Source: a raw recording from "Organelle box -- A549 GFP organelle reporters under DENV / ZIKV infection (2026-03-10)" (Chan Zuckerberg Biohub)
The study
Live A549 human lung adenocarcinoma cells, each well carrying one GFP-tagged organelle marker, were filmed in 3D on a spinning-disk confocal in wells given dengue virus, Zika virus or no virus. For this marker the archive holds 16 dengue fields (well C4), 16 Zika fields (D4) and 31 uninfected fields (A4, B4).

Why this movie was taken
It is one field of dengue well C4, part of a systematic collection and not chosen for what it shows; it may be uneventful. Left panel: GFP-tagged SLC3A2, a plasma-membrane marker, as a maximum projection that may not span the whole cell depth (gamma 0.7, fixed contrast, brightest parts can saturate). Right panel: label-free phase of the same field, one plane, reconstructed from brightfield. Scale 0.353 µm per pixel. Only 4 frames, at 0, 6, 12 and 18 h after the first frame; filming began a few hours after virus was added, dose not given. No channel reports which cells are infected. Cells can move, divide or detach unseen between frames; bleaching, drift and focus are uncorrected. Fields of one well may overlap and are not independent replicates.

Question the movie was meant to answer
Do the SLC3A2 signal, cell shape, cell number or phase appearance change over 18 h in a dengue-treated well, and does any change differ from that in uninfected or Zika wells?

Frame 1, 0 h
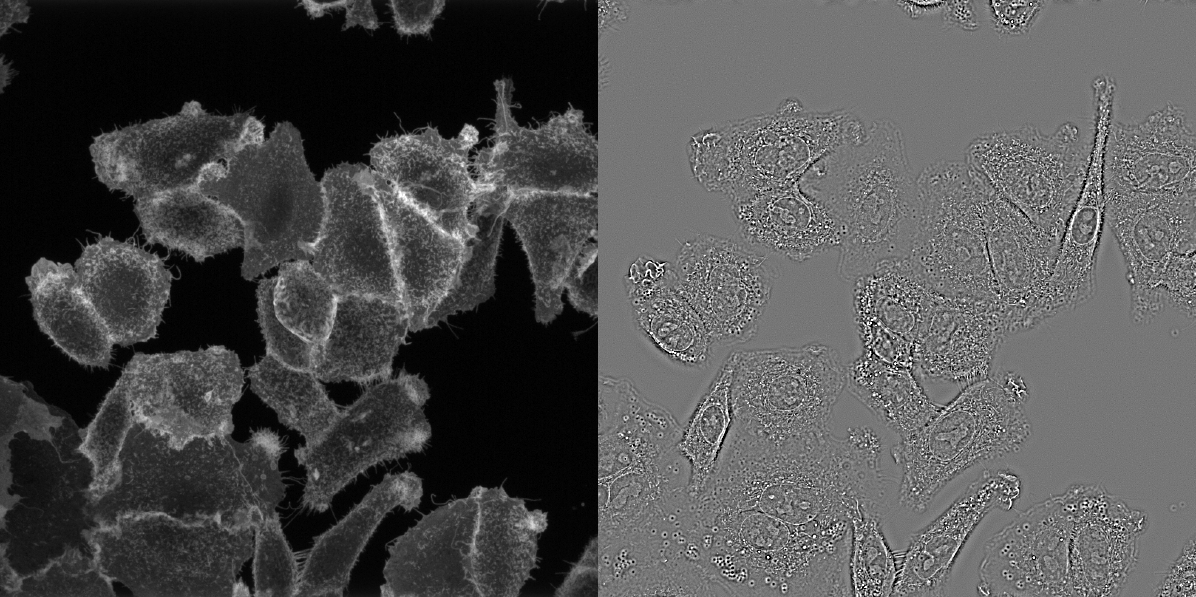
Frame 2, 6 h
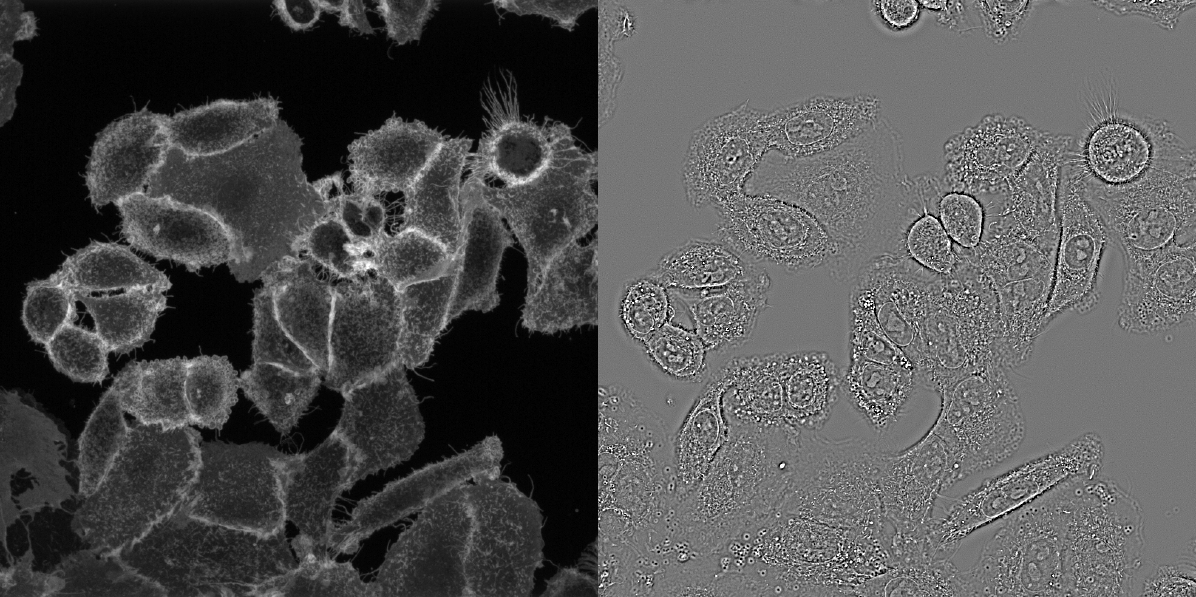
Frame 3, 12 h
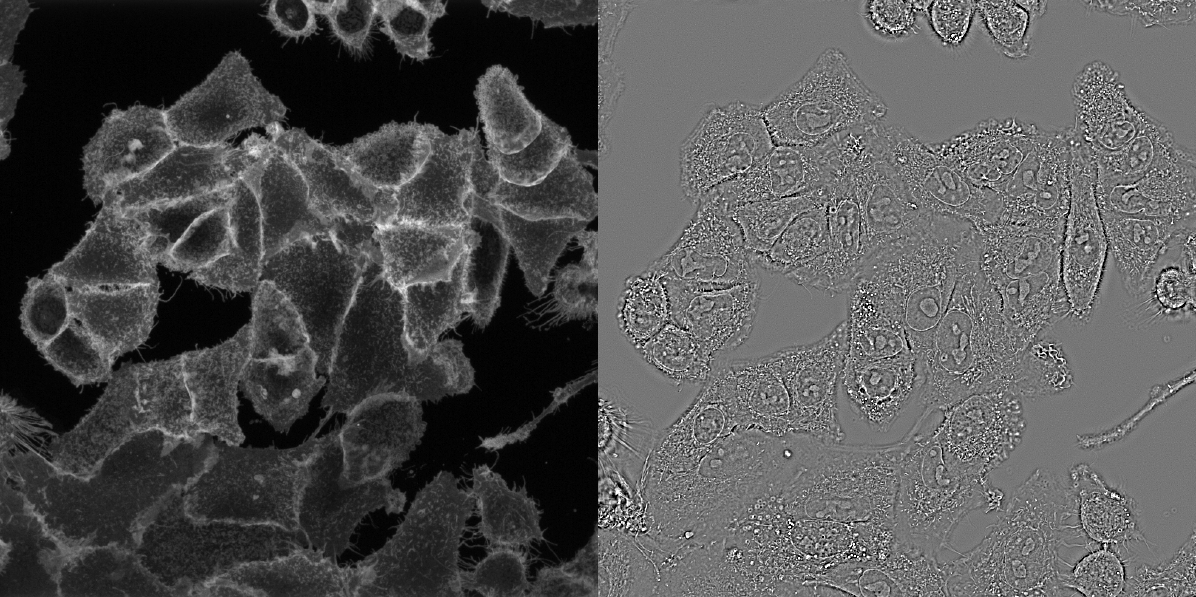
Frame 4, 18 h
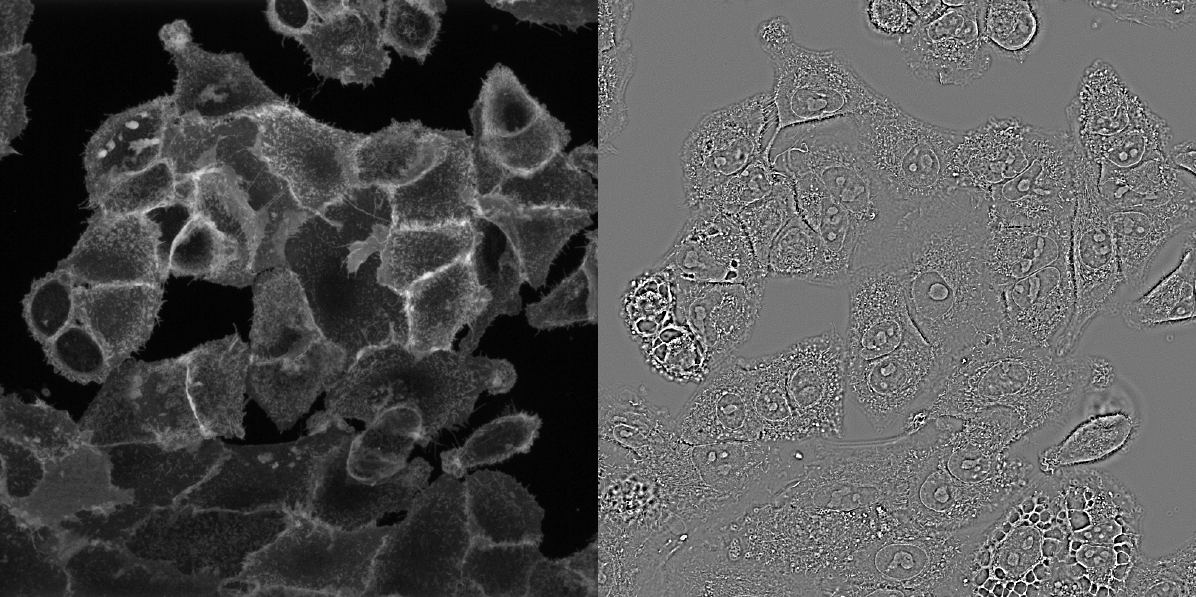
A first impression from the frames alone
Vacuolation seems to affect sister cells together. Seen: a pair joined by a thin bridge at 12 h is replaced at 18 h by two foamy cells sharing a straight contact. The left compact pair, present since the two-cell group became four by 6 h, also turns foamy in both members, while the larger cells of that cluster show little or none. Inference: the trigger, for example virus or damaged endolysosomes, could be inherited through division, or recent division could make cells prone to vacuolation. A foamy neighbour that did not visibly divide between 12 and 18 h argues that lineage is not the whole story, and local spread remains possible. Identities across 6 h gaps are probable, not certain.

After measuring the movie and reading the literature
Probable sister cells turn foamy together, lineage unproven
In one dengue-treated field, 4 of the 5 lung cancer cells that filled with large clear bubbles by 18 h belonged to two probable sister pairs, but the fifth had not visibly divided and other recently divided pairs stayed normal, so shared ancestry cannot be told apart from sitting side by side.

The test that would decide this, sisters against equally close non-sisters on continuous tracks with infection stained, cannot be run on four frames. What can be said is narrower.

Five A549 cells in this dengue-treated field are full of large clear vacuoles at 18 h, and four of them form two probable sister pairs. At the left, two touching cells become four by 6 h; the compact two turn foamy, while of the larger two one has a few vacuoles and the other essentially none. At the lower right, two rounded cells joined by a bridge at 12 h give way to two foamy cells with a straight contact. The flat cell beside them, with no visible division, is just as foamy. Dark rimmed area jumps only in the last interval: 58 to 644 px, 0 to 442 px and 0 to 740 px for the compact pair, bridged pair and undivided neighbour. Phase is one plane, so projection did not make the foam, though vacuoles out of plane could be missed.

Does kinship matter? The counts do not decide. Of six probable pairs, two are both foamy, three neither and one unequal. The left island splits along probable sister pairs, but two foamy cells of four do so by chance one time in three; the trio, all foamy, cannot discriminate. The small P value under random labelling ignores spatial clustering and was chosen after the fact. Equally, the undivided neighbour could be kin, so it does not refute lineage. Recent division alone is not enough, and no large vacuoles were seen at 12 h to be handed down.

None of five other movies repeats the strongly concordant pairs. Three dengue fields of the same well show foamy cells, single or touching cells of unequal grade; in DENV_8 one sits against an unaffected long-term partner, a possible discordant pair whose division was not seen. In the main movie a cell with a vacuole ring at 12 h lost it by 18 h while its neighbour had none. One Zika field has some vacuolated cells, one uninfected field no clear ones. The automatic score rose in DENV_2, DENV_15 and Zika, fell in DENV_8 and DENV_10, and so supports no claim about virus.

The best account is late, patchy vacuolation in which sisters share place and history; a true lineage effect stays possible at about one in four. Infection, mechanism and vacuole identity are untested. No source paper exists. Shared vacuoles and correlated death modes in A549 sisters are already described under a toxin (PMC6039982), which leaves only a possible new setting.

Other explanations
1. Lineage effect: an infected or damaged mother gives both daughters the same fate (about 25%). For: 2 of 2 strongly foamy pairs are concordant in the main movie; the left island splits along the probable sister pairs; the undivided neighbour could itself be the mother's sister. Against: that island split happens by chance 1 time in 3, and the trio, all foamy, cannot discriminate; 1 unequal pair in this field, 1 possible discordant pair in DENV_8, and no second concordant pair in 5 movies. Fully random labelling gives P of 0.0004-0.0009, but that is post hoc, assumes 40-50 cells and 6 pairs, and ignores spatial clustering.
2. Recent division alone (about 5%): 3 other probable pairs or dividing cells from about 6 h stay non-foamy, and 1 of 5 foamy cells did not visibly divide.
3. Ready-made vacuoles handed down: disfavoured, as none are seen in these cells at 12 h; single plane and 6 h gaps leave it open.
4. Artefact or lipid droplets: under 3%; early droplets are smaller and look different.
5. Wrong identities across gaps: about 10%, overlapping with the above.

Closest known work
PMC6039982, opened at passages: continuous single-cell tracking of A549 cells given yessotoxin. Same: A549, sister cells share vacuoles, and sisters tend to die in the same way; the Figure 11 caption describes vacuoles passing from mother to daughters. Differs: toxin and not virus, and vacuoles already in the mother. What is left as new is only a possible case, 2 probable pairs in a dengue-treated well, with foam first seen 6 h or more after division was first evident.
Not opened, openings seen in search only: PMC11581322, BK polyomavirus vacuolates a fraction of renal epithelial cells; PMC9267113, drug-induced vacuolation of A549; PMC8121593, dengue exposure vacuolates monocytic phagocytes. None of these openings mentions sister cells. Checks returned nothing on sister concordance of dengue-linked vacuolation; the search covers openly licensed titles and abstracts only.

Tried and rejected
Automatic spot area as a score between fields: rejected, it falls in DENV_8 and DENV_10 although foamy cells are seen there. Random-label P value: rejected as evidence. 'Larger left cells show none': amended, the upper one has a few. Recent division as sufficient cause: rejected. A central cell has a ring of small vacuoles at 12 h while the cell touching it has none, and the ring is gone at 18 h: this speaks against simple concordance between touching cells and against an always progressive process, but kinship is unknown. No blind scoring and no full census of pairs in the other movies was made. ZIKV_3 and the other three listed uninfected fields were not opened (limit of five).

